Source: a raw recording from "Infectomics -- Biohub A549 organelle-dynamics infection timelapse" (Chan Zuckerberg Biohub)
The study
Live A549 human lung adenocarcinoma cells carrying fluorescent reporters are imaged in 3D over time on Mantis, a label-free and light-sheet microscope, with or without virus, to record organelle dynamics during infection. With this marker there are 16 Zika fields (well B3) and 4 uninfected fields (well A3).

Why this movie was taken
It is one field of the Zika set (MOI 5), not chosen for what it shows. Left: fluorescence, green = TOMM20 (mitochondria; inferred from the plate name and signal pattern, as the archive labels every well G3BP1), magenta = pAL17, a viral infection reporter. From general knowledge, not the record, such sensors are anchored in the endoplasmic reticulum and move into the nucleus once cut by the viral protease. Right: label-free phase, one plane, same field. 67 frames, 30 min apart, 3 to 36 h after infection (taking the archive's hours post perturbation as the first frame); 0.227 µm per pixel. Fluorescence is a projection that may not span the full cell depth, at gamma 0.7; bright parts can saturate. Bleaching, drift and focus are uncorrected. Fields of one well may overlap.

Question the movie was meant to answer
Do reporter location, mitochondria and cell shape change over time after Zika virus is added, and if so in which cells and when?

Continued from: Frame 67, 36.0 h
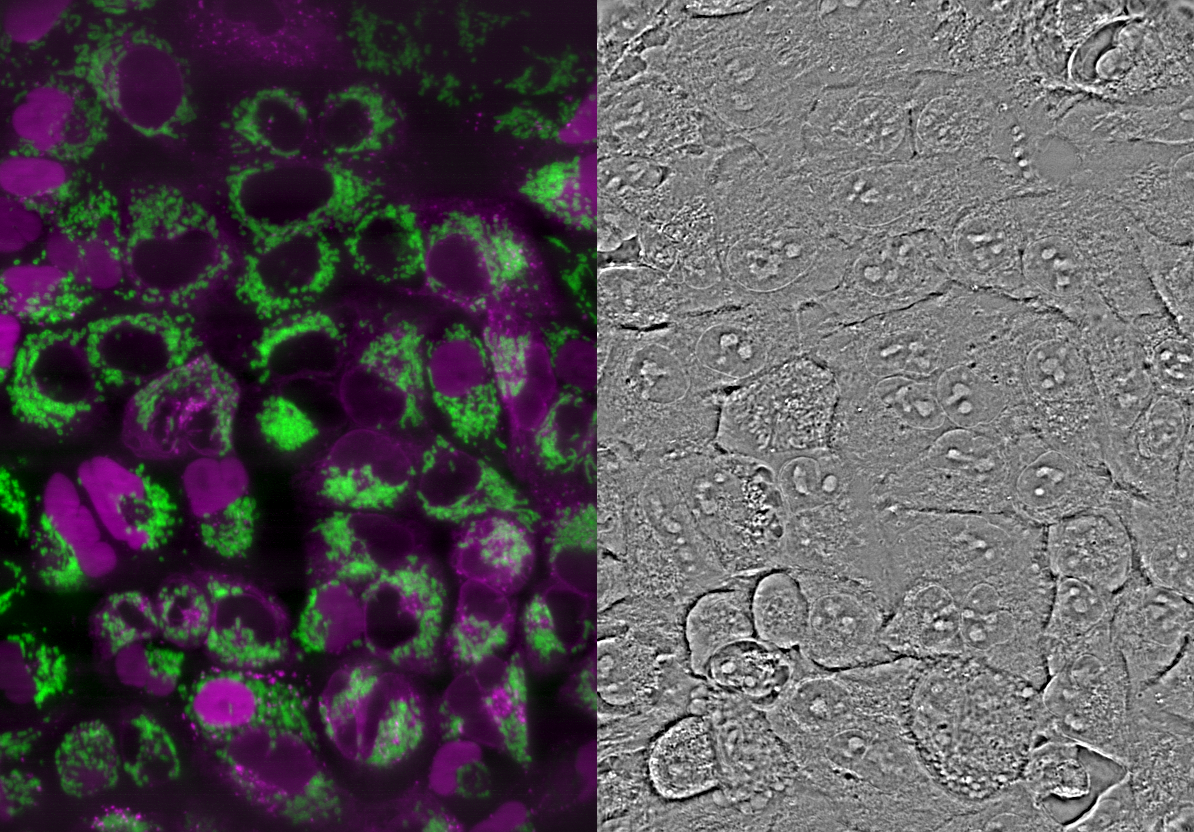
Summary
Zika RNA is translated at the ER, and the viral protease should free ER-anchored pAL17 to enter nuclei. At 3 to 13.5 h pAL17 mainly marks nuclear envelopes, cytoplasm and puncta, with a variable nuclear baseline. An upper-left edge nucleus then begins to fill at about 14 to 16 h, and a lower-cluster nucleus follows from about 17 h and becomes the brightest. By 27 h about a dozen nuclei, most on the left, stand evenly above their own cytoplasm, and about fifteen by 36 h. They brighten while the cytoplasm around them dims.

Meanwhile the sheet closes its gaps by migration and keeps dividing: about fifteen cells yield daughters between 8.5 and 36 h. TOMM20 networks reorganize at mitosis but rarely collapse. One lower-left cell, rounded from 3 h, blebs and smooths repeatedly, and several cells contract late.

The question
Yes for reporter location, in a subset of cells. The first rises come at 14 to 19 h; the lobed-nucleus cell and the daughters of the 15.5 h division climb mainly from 20 to 30 h. Other nuclei, notably in the upper centre, stay dark inside TOMM20 rings. Three uninfected fields imaged the same way show no comparable spread: nuclei mostly darken relative to cytoplasm, and counts of filled-looking nuclei do not climb as they do here. A second field of the Zika well shows the same rise from about 15 to 20 h. This matches protease-cleaved nuclear reporters in infected A549 and other cells (PMC5850402, PMC9640912), so viral protease activity is now the likeliest cause, though there is no viral stain. Mitochondria and cell shape change mostly with division and migration. Late contraction and blebbing (32 to 36 h) affect some reporter-filled cells, but other cells too, so a link to infection is unproven.

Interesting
1. Reporter-filled nuclei lie beside dark ones despite MOI 5. Both daughters of one cell that divided at 15.5 h fill together, and the multilobed nuclei of the upper-left group, probably sisters, do too. This could reflect infection before division, shared state, or local spread. The difference is fairly certain, the cause is not. Track lineages, then stain the same cells for NS3 or double-stranded RNA.

2. A reporter-positive cell divides: in the upper left, nuclear pAL17 floods the cell at 32 h, two bodies appear at 33.5 h, and both nuclei refill from 34 h. Cells with viral protease activity can apparently still cycle and pass freed reporter to both daughters. I am confident of the division, less of infection. Compare mitotic rates in reporter-positive, reporter-negative and uninfected cells, with viral staining.

3. Reporter-filled cells survive long here. The lower-cluster cell stays spread for about 19 h after its nucleus began to fill, whereas with a similar reporter in A549 cells more than half died within 16 h of nuclear entry (PMC5850402). Virus strain, dose or reporter sensitivity could explain this. The survival is clear, the comparison loose. Image beyond 36 h with a caspase sensor and follow the reporter-filled cells that contract late.

